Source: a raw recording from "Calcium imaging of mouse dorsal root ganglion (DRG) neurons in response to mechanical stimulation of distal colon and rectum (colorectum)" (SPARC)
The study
The authors image whole mouse dorsal root ganglia (DRGs, T12 to S1), harvested with the colorectum and spinal nerves still attached and kept in 32–34°C Krebs solution. They apply distension, mucosal shear and then chemicals to the colorectum to characterise its sensory neurons and map where they lie.

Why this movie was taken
It is one of many routine recordings, not chosen for what it shows. L5 DRG, female, 15.7 weeks, saline group (not explained in the record); by file name the stimulus is mucosal shear (fluid flow along the lining; 20–30 ml/min in the record). VGLUT2 neurons express the calcium sensor GCaMP6f (brighter when calcium rises); few serve the colon. Widefield. Top: fluorescence, reduced in size. Bottom: same field, aligned, local rise over baseline relative to surroundings (black none, white 4%), lightly smoothed; it hides field-wide changes, and focus shifts, movement or debris can light it up; rings or crescents are probably dust. 175 frames, 0–34.8 s, one in 12 of 2100 kept, so brief events can be missed. Stimulus onset and scale unknown; the record's pixel size and frame rate do not fit this file.

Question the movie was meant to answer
Do any neurons in this ganglion change calcium during mucosal shear, and if so where and when?

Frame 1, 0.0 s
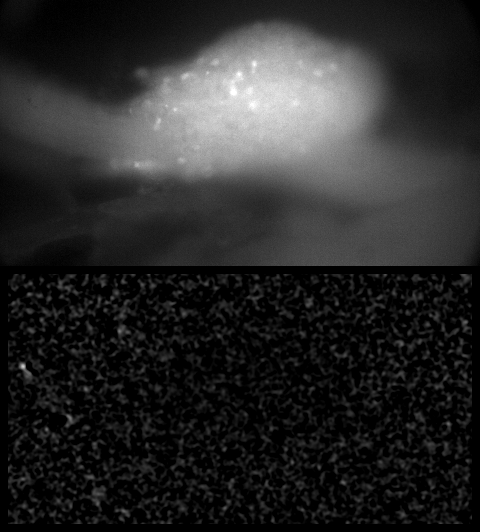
The ganglion is at rest as far as this frame shows, with no convincing calcium rise in any neuron. An L5 DRG houses the cell bodies of sensory neurons, each wrapped by satellite glia and sending one axon that splits toward the periphery and the spinal cord. Somata make almost no synapses with each other, so a response should appear as isolated cells lighting up. Shear should bend or stretch mucosal nerve endings, perhaps with help from epithelial signals. The resulting spikes travel up the axon, and those that invade the soma open voltage-gated calcium channels, brightening GCaMP6f within a fraction of a second and fading over roughly a second. In mice, colon afferents come mostly from thoracolumbar and lumbosacral ganglia either side of L5, so responders may be rare or absent.

The VGLUT2 neurons give the ganglion a diffuse glow, much of it from out-of-focus cells, while the axon-filled nerve trunks at each end are dimmer. A few dozen somata stand out, which could mean strong sensor expression, high resting calcium or injury from dissection, but not necessarily firing. These cells show no matching local rise; the clearest signals lie over or beside the nerve trunk, one near a dark speck, and are probably debris.

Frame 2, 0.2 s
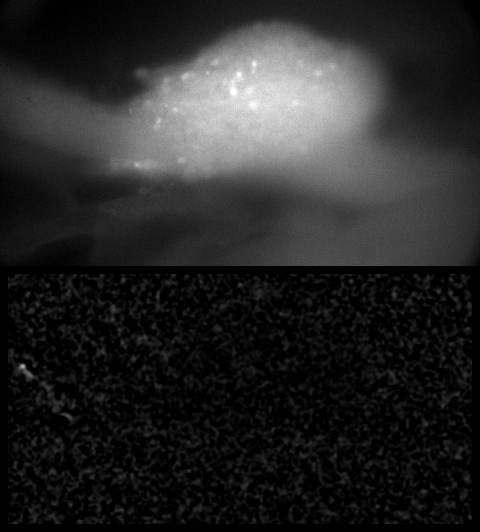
The neurons stay quiet over this fifth of a second: none of the somata that stand out in the ganglion shows a local GCaMP6f rise above the background flicker. A spike burst reaching a soma should start to brighten the sensor on this timescale, so any afferent firing here was too weak to detect, belonged to cells too deep to resolve, or did not invade the soma.

The only structured signals remain outside the neuron-rich part, over the nerve trunk, where the spot and crescent persist and a faint streak now lies between them. Calcium entering axons could in principle light up a trunk, but this streak cuts obliquely across the direction the fibres run, and the crescent borders a dark patch, as a slightly displaced particle would. That strengthens the debris reading. Without a known stimulus onset, this silence could simply be baseline, before shear reaches the mucosal endings.

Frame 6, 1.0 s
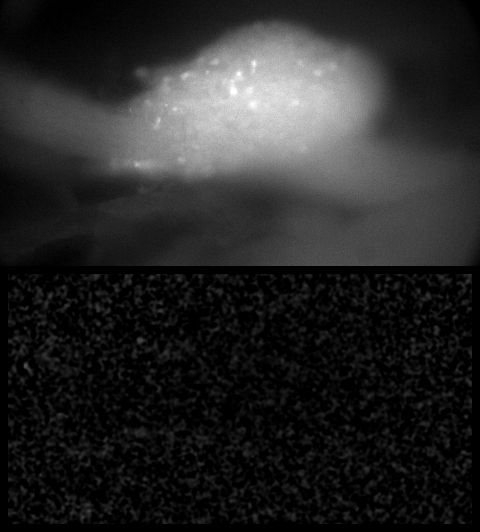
The ganglion's neurons remain essentially silent through the first second: no soma in the main cluster shows a GCaMP6f rise that builds and holds above the flicker. A strong burst should have brightened the sensor and still been decaying at this sampling, so this argues against vigorous firing in the visible cells, though a few spikes could go undetected.

One weak candidate is the small, blurred, rounded body protruding from the ganglion's edge near the nerve trunk, where a faint spot becomes more compact from 0.6 to 1.0 s. It could be a superficial neuron with slowly rising calcium, but the spot barely exceeds noise. The ganglion shifts by only a small fraction of a cell width and the somata do not sharpen measurably, so noise or that slight shift is at least as likely.

The streak over the trunk has gone, and the crescent has almost faded while the spot weakens. The dark speck beside the spot has meanwhile moved away from the ganglion. Moving debris explains these differing shapes and fading better than axonal calcium.

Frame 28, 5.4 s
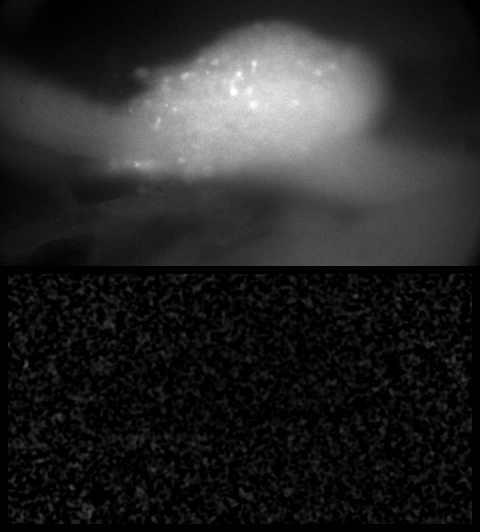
The ganglion's neurons show no convincing response through 5.4 s. No soma develops a GCaMP6f rise that builds and holds, and the brightest somata keep much the same resting signal. A faint patch near the ganglion's edge at 3.2 s is gone by 4.0 s and barely exceeds the flicker. The candidate in the protruding body also fails to persist, which weakens the idea of a slow calcium rise there. Sustained firing in visible cells should have shown over four seconds, so either shear has not reached the endings or few of these neurons serve the colon. Brief bursts between samples could still be missed.

The spot and crescent over the nerve trunk strengthen together at 2.4–3.2 s, fade, and return at 4.8–5.0 s. The dark speck swings with them, lying farthest from the ganglion at about 2.8 s and closer by roughly a cell width at 5.0 s, while the trunk's edges and fibre texture stay put. Loose debris swaying over still tissue, perhaps pushed by bath flow, therefore fits better than axonal calcium or movement of the nerve itself.

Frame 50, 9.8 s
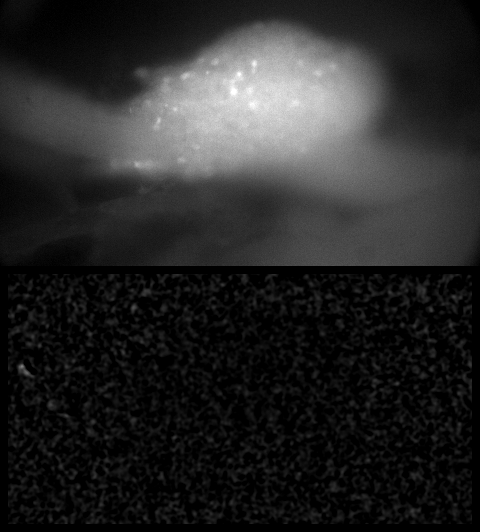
The ganglion's neurons stay silent through 9.8 s. No soma shows a GCaMP6f rise that builds and holds, and the ones that began bright are still bright without matching local increases. Their steady brightness, unchanged over nearly ten seconds, fits strong sensor expression or chronically raised calcium better than spike-driven transients. If shear is already acting on the mucosa, the visible somata are probably not colon afferents, or they fire too little to register; if it has not started, this is still baseline.

The crescent on the nerve trunk waxes and wanes, strongest at 9.0 s, always beside the same dark speck. A second spot near the trunk's lower margin is clearest at that moment too, and a faint patch in the bath beyond the protruding body, where no soma is visible, appears at 6.2, 7.6 and 9.0 s. Separate places brightening together, one off the tissue, point to recurring small movement, perhaps from perfusion, rather than axonal calcium.

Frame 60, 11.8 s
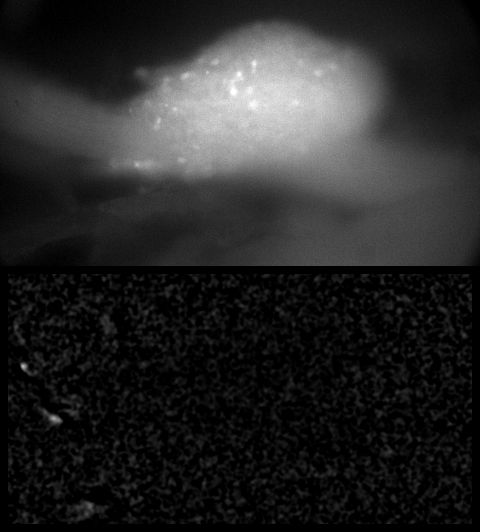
The ganglion's neurons still show no response at 11.8 s. No soma develops a local GCaMP6f rise, and the bright ones keep their steady glow without any measurable loss of sharpness, so neither calcium entry nor a focus change has altered them.

The strongest signals since the opening seconds appear outside the neuron-rich area. They are nearly absent at 10.8 s and already bright by 11.6 s: a spot and an oblique streak over the nerve trunk, with weaker patches in the bath and the darker tissue below. The trunk's dark speck now sits about half a cell width farther from the ganglion, while the trunk's edges and fibre texture stay where they were. Loose material lying across the trunk, probably a strand or a string of particles, therefore seems to have swung outward and uncovered slivers of tissue. Active axons would brighten along the fibres and could not light cell-free bath at the same moment. Flow in the bath could push such a strand, but so could flow through the attached gut, so the swing does not date stimulus onset.

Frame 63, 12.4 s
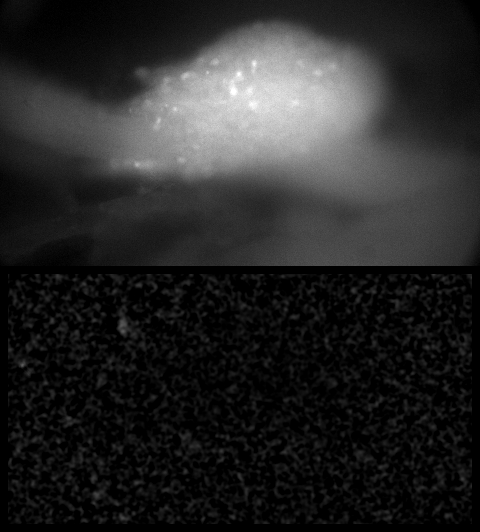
The ganglion's neurons remain silent through 12.4 s. No soma develops a local GCaMP6f rise, and the bright ones hold their steady glow, so there is still no sign of shear-driven spikes invading visible cell bodies.

The loose material over the nerve trunk swings back. The spot and oblique streak weaken through 12.0 and 12.2 s and are almost gone by 12.4 s, while the dark speck moves nearly a cell width toward the ganglion. A fade over about half a second could by itself suit decaying axonal calcium. However, the speck's return and the simultaneous fading of the patch in the darker tissue below point to moving debris over a trunk that is itself still.

The clearest local signal is now a weak patch in the bath just beyond the protruding body. No soma is visible there, and it lies slightly nearer the ganglion than the bath patch seen at 11.8 s. It is probably another piece of the swaying material rather than a neuron responding.

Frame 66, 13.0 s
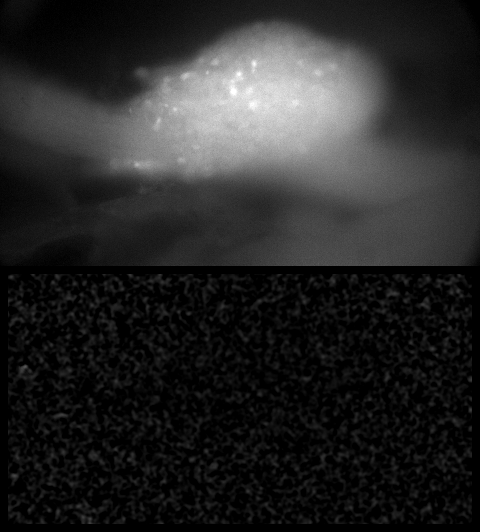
The ganglion's neurons stay silent through 13.0 s. No soma develops a GCaMP6f rise that builds and holds, and the bright cells keep their steady glow, so nothing yet suggests that shear-evoked spikes are invading visible cell bodies.

The loose material over the nerve trunk overshoots and swings out again. A short streak beside the dark speck and an arc along the trunk's lower margin appear together at 12.6 s, when the speck lies closest to the ganglion in this interval, persist at 12.8 s and have weakened by 13.0 s as it moves away. Axons carrying an afferent volley should brighten along the fibres, whereas these two signals are confined to small marks on a trunk that does not move. Their repeated return fits debris rocking to and fro, perhaps in uneven bath flow.

The bath patch beyond the protruding body persists faintly at 12.6 s before vanishing. That brief glow still has no visible soma beneath it, so it remains weak evidence of a neuronal response.

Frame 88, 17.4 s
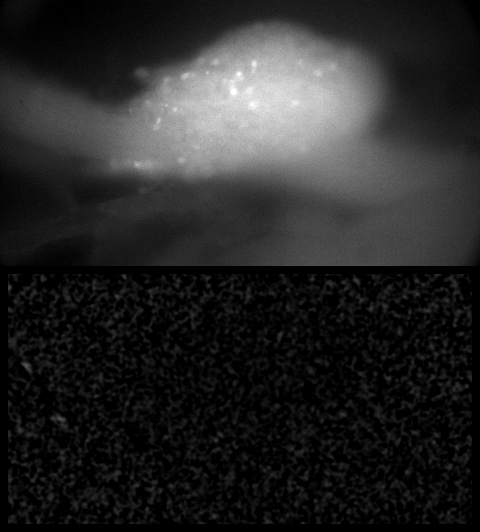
The ganglion's neurons stay silent to 17.4 s, halfway through the recording. No soma develops a GCaMP6f rise that builds and holds, and the same bright cells keep their steady glow. If shear is already acting, any afferents it excites are probably in other ganglia, too deep to resolve here, or firing too little to load their somata with detectable calcium. If it is not, this is a long, stable baseline showing little spontaneous activity.

The loose material over the nerve trunk keeps rocking. The mark beside the dark speck is a thin streak at 13.8 s, almost gone by 14.4 s, and bright at 14.8 s with an oblique tail across the trunk. It is a crescent at 16.0 s and a compact spot by 16.4–16.6 s, when a second spot joins it at the trunk's lower margin and the speck has swung about a cell width outward. Both weaken by 17.4 s. Calcium in a fixed group of axons should brighten and fade without changing shape this way, whereas debris displaced in varying directions would uncover different slivers of the still trunk beneath.

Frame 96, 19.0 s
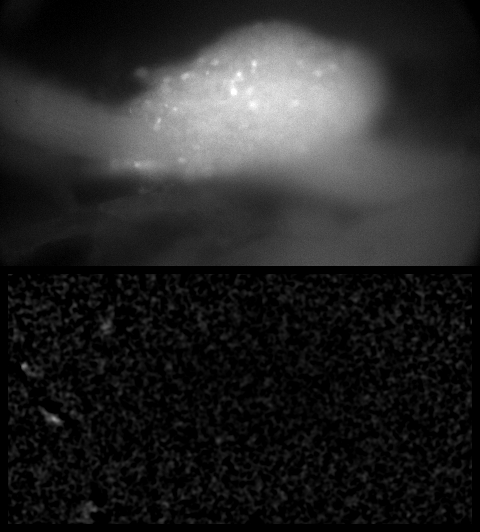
The ganglion's neurons stay mostly silent through 19.0 s. The bright cells keep their steady glow, but in the last moment a faint rounded GCaMP6f rise appears at the ganglion's lower margin, near a group of dim somata. It is too new to tell a calcium transient from flicker.

The loose material over the nerve trunk swings outward, much as it did at 11.8 s. Local signals are almost absent at 18.4 s, then emerge at 18.8 s and strengthen by 19.0 s in four places: beside the dark speck, along the trunk's lower margin, in the bath beyond the protruding body and in the darker tissue below. The speck also sits farther from the ganglion than at 17.4 s, while the trunk itself stays in place. An afferent volley would not be expected to brighten cell-free bath and separate tissue with the trunk, so moving debris remains the better explanation. Uneven bath flow is a likely driver. Gut contractions are less likely if the bath contained nifedipine, as in this group's earlier preparation (PMC6513768), and neither dates the shear.

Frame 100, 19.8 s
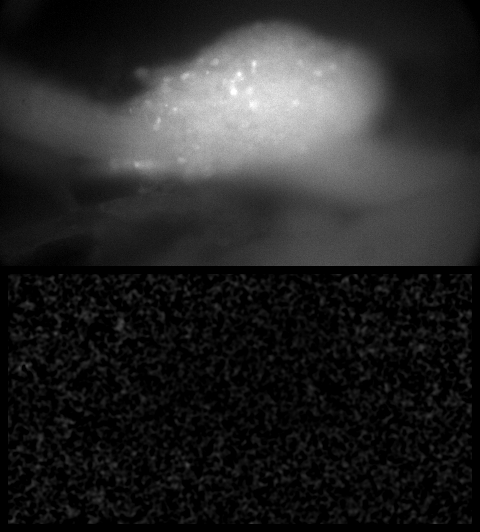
One neuron at the ganglion's lower margin probably fires briefly. A rounded, soma-sized rise, just visible at 19.0 s, is clearest at 19.2 s and has mostly faded by 19.6 s, the fast rise and slower decay expected of GCaMP6f after one or a few spikes. It is the strongest local rise within the ganglion over the recording, and the ganglion does not shift measurably as it appears. The same spot brightens briefly in three other recordings of this ganglion, two with probable distension and one with shear, which favours a real cell. It also argues against a response specific to shear, so spontaneous firing is a good guess. The rise is only about 1% of the local glow, below the 3% usual for a single spike in a similar preparation (PMC6513768). Haze from neighbouring cells could dilute it, and movement cannot be fully excluded.

The loose material over the nerve trunk swings back at the same time. The dark speck returns toward the ganglion as the marks beside it and at the trunk's lower margin dwindle, nearly gone by 19.8 s, so these still look mechanical. The bright somata keep their steady glow.

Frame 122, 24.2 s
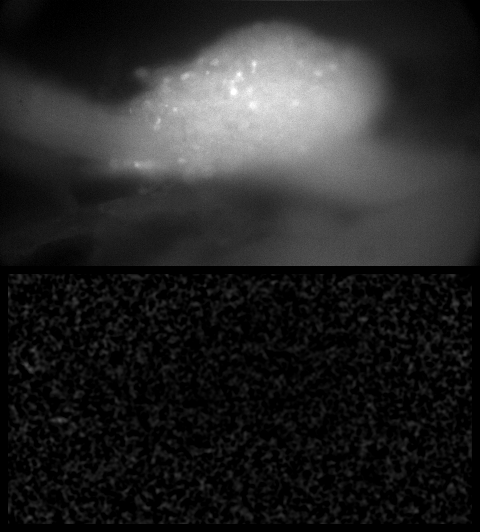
The ganglion's neurons remain silent through 24.2 s, and this is one of the calmer stretches so far. No soma develops a GCaMP6f rise that builds and holds. The neuron at the lower margin that probably fired at 19.2 s shows no second clear transient in the sampled frames, so any activity there is sparse rather than a sustained discharge. The bright somata keep their glow.

The loose material over the nerve trunk makes only small movements. A thin sliver beside its dark speck is clearest at 21.2 s, weaker at 22.0 s and almost lost by 22.8 s. At 24.2 s it returns faintly with a spot at the trunk's lower margin, while the speck again sits slightly farther from the ganglion. That pairing of displacement and signal matches the earlier swings, so it adds no evidence of axonal calcium. Any shear acting now has not visibly recruited these cells.

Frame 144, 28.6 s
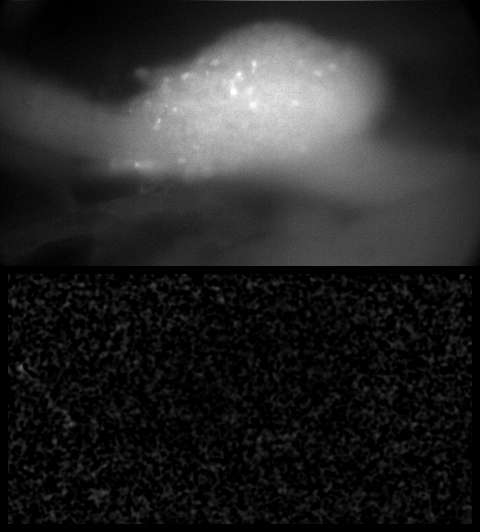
The ganglion's neurons remain silent through 28.6 s. No soma develops a GCaMP6f rise that builds and holds, and the visible somata keep their shape and sharpness. The brightest central soma is clipped at full scale here, so a modest rise in that one cell could be hidden. Any shear acting now still recruits no other visible cell.

The loose material over the nerve trunk keeps rocking. Its two marks do not always rise together: the lower margin leads faintly at 25.6 s, the streak beside the speck dominates at 26.4 s, both are clear at 27.2 s, and both weaken by 28.6 s. Debris swinging one way and then the other should uncover different slivers in turn, as seen here, whereas axons carrying one volley should brighten together along the fibres. A patch in the cell-free bath beyond the protruding body is faint at 26.4 s and clearer at 28.2 s, both times with the speck swung toward the ganglion. That fits the same movement rather than a neuron.

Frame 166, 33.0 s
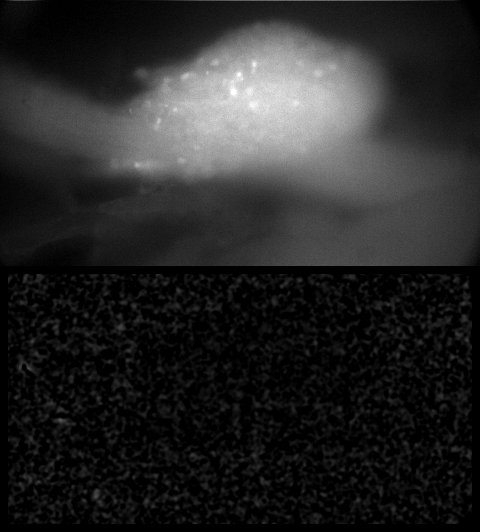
The ganglion's neurons remain silent through 33.0 s, close to the end of the recording. No soma develops a GCaMP6f rise that builds and holds, and the same cells keep their steady glow. With so few colon afferents expected at L5, this fits a ganglion that shear barely recruits, but undated shear, deep cells or weak firing could give the same result.

At 30.8 s a broad stretch of the ganglion near its trunk-side upper edge dims by about 1%, just after the bath above it brightens. The dim region moves toward the lower margin at 31.0 s and has gone by 31.6 s. It spans many cells and slides across them, so an out-of-focus object passing overhead is likelier than a fall in neuronal calcium.

The loose material over the nerve trunk also swings at least twice. At 29.4–29.6 s the spot beside its speck peaks along with an oblique streak and an elongated patch in the bath beyond the protruding body. All have weakened by 30.0 s. The lower-margin streak returns at 30.0–30.2 s and again at 32.2 s. The trunk beneath stays still and active axons should stay in place, so this supports moving debris.

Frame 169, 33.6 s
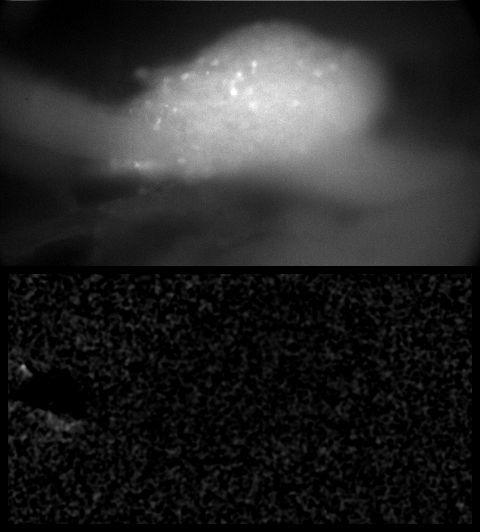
The ganglion's neurons stay silent through 33.6 s, but the nerve trunk abruptly dims over a wider area than at any earlier moment. The loss first shows at the trunk's outer end at 33.2 s. By 33.4 s it covers a broad stretch nearer the ganglion, about 4–5% below baseline, and it persists at 33.6 s. The spot beside the dark speck and the lower margin brighten meanwhile, though part of the marginal rise may only reflect comparison with the darkened trunk.

Falling axonal calcium is an unlikely cause. No preceding rise fills that stretch, and a loss that slides inward along the trunk within about 0.2 s and darkens a whole block of fibres is too abrupt. An out-of-focus object drifting over the trunk and blocking its light explains this better. The speck swings toward the ganglion as it has before, so its movement needs no larger tug on the nerve.

The bath patch beyond the protruding body returns at 33.2–33.4 s and is gone by 33.6 s, still without a visible soma. The somata keep their outlines, so the ganglion itself stays in focus.

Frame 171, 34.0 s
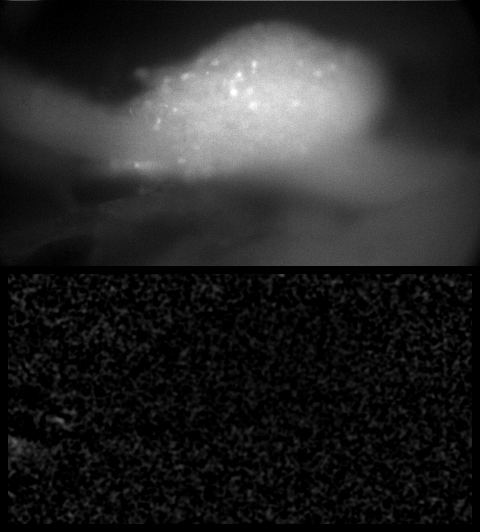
The ganglion's neurons stay silent through 34.0 s, while the nerve trunk quickly recovers from its abrupt dimming. The dark region retreats to the trunk's outer end at 33.8 s and has nearly gone by 34.0 s. The spot beside the speck fades by 33.8 s, and the lower-margin streak shrinks to a short sliver.

Loss and recovery within under a second do not look like axonal calcium, which has no evident reason to fall below rest and rebound across a whole block of fibres. As the dimming leaves the trunk, a diffuse bright patch appears in the darker tissue just below the trunk's outer end. One drifting, out-of-focus object can explain both, because it would block light over the bright trunk yet look brighter than the dark tissue behind it. The nerve need not have moved, and nothing here dates the shear.

The somata near the trunk keep their outlines and show no local rises, so the passing object leaves the ganglion's cells unaffected.

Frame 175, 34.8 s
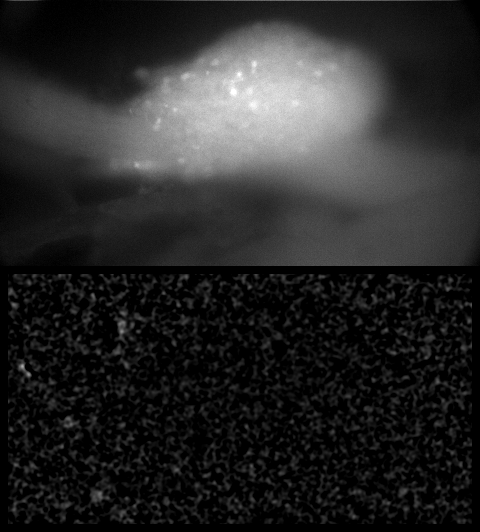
The ganglion's neurons end the recording quiet, with no soma showing a GCaMP6f rise that builds and holds in these last frames, and the visible somata keep their outlines.

The diffuse patch below the trunk's outer end spreads toward the ganglion by 34.2 s, shifts deeper into the darker tissue by 34.4 s, fades at 34.6 s and is gone by 34.8 s. A signal that travels across tissue boundaries fits a drifting out-of-focus object better than axonal calcium. The crescent beside the speck, the bath patch and a spot in the darker tissue then appear together, as in earlier swings of the loose material. The stronger flicker in this last frame matches that in the first, so it comes from the smoothing over time and not from the tissue.

So over 35 s one neuron, at the lower margin at about 19 s, probably fires briefly, and no other resolved soma responds convincingly. Few colon afferents at L5 is a plausible reason, but undated shear, deep cells and brief or weak firing remain possible.

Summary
Each sensory neuron in the DRG sends one axon that splits toward the periphery and the spinal cord. Shear is expected to deform mucosal endings, and spikes reaching the soma would admit calcium and brighten GCaMP6f. Here nearly all resolved VGLUT2 neurons stayed quiet from 0 to 34.8 s, and the cells that began bright kept a steady glow. The exception is one probable neuron at the ganglion's lower margin, which brightened by about 1% at 19.0–19.4 s. The same spot brightens briefly in three other recordings of this ganglion, so it is probably a real cell. A weaker candidate in the protruding body (0.6–1.0 s) did not persist.

The larger changes lay over the nerve trunk but were probably not neural. A dark speck and nearby marks moved to and fro, notably at 9.0, 11.8, 19.0, 27.2 and 29.4 s, with patches in cell-free bath, while the trunk stayed still. Loose debris swaying in the bath fits best. Broad dimming slid over the ganglion at 30.8–31.4 s and over the trunk at 33.2–33.8 s, as out-of-focus objects passing overhead would produce.

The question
One neuron, at the lower margin near 19.2 s, probably changed calcium, but nothing ties it to shear: stimulus onset is unknown and the same spot also brightens in recordings of probable distension. The movie answers the question only partly. It argues against strong, sustained firing in the other resolved somata. In the probable distension recordings of this ganglion, a few other somata brighten for one to several seconds, so the sensor can report activity here; those sites stay flat in this movie. Sparse shear responses at L5 are expected: in an earlier study only 7 of 791 lumbosacral colorectal afferents lay in L5, and all were high-threshold muscular, none mucosal (PMC6513768). The movie still cannot show that shear failed to excite L5 afferents. One frame in 12 was kept, deep cells are blurred, the brightest soma is clipped at full scale, and a change shared by the whole ganglion would be hidden.

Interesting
1. A few dozen somata stay bright without local transients. They may express more sensor, hold higher resting calcium or be injured. The steady glow is clear, apart from the clipped cell, but its cause is not. Ratiometric calcium imaging, a dead-cell dye and a depolarising potassium pulse would separate these.

2. The lower-margin neuron probably fires sparsely, once here and up to three times in another recording of this ganglion, under either stimulus. Spontaneous firing is my best guess, and a weakly driven colon afferent is possible. I am moderately confident that it is a cell, because the spot recurs in four recordings, but its signal is small. Full-rate recording with a no-stimulus baseline and nerve stimulation would test this.

3. The mobile marks and passing shadows mimic calcium signals although the trunk does not move. I am confident of the stillness and less sure what the debris is. Pausing perfusion and rinsing the ganglion should abolish these marks and spare real transients. Gut contraction is a less likely driver if nifedipine was in the bath, as in the group's earlier work (PMC6513768).

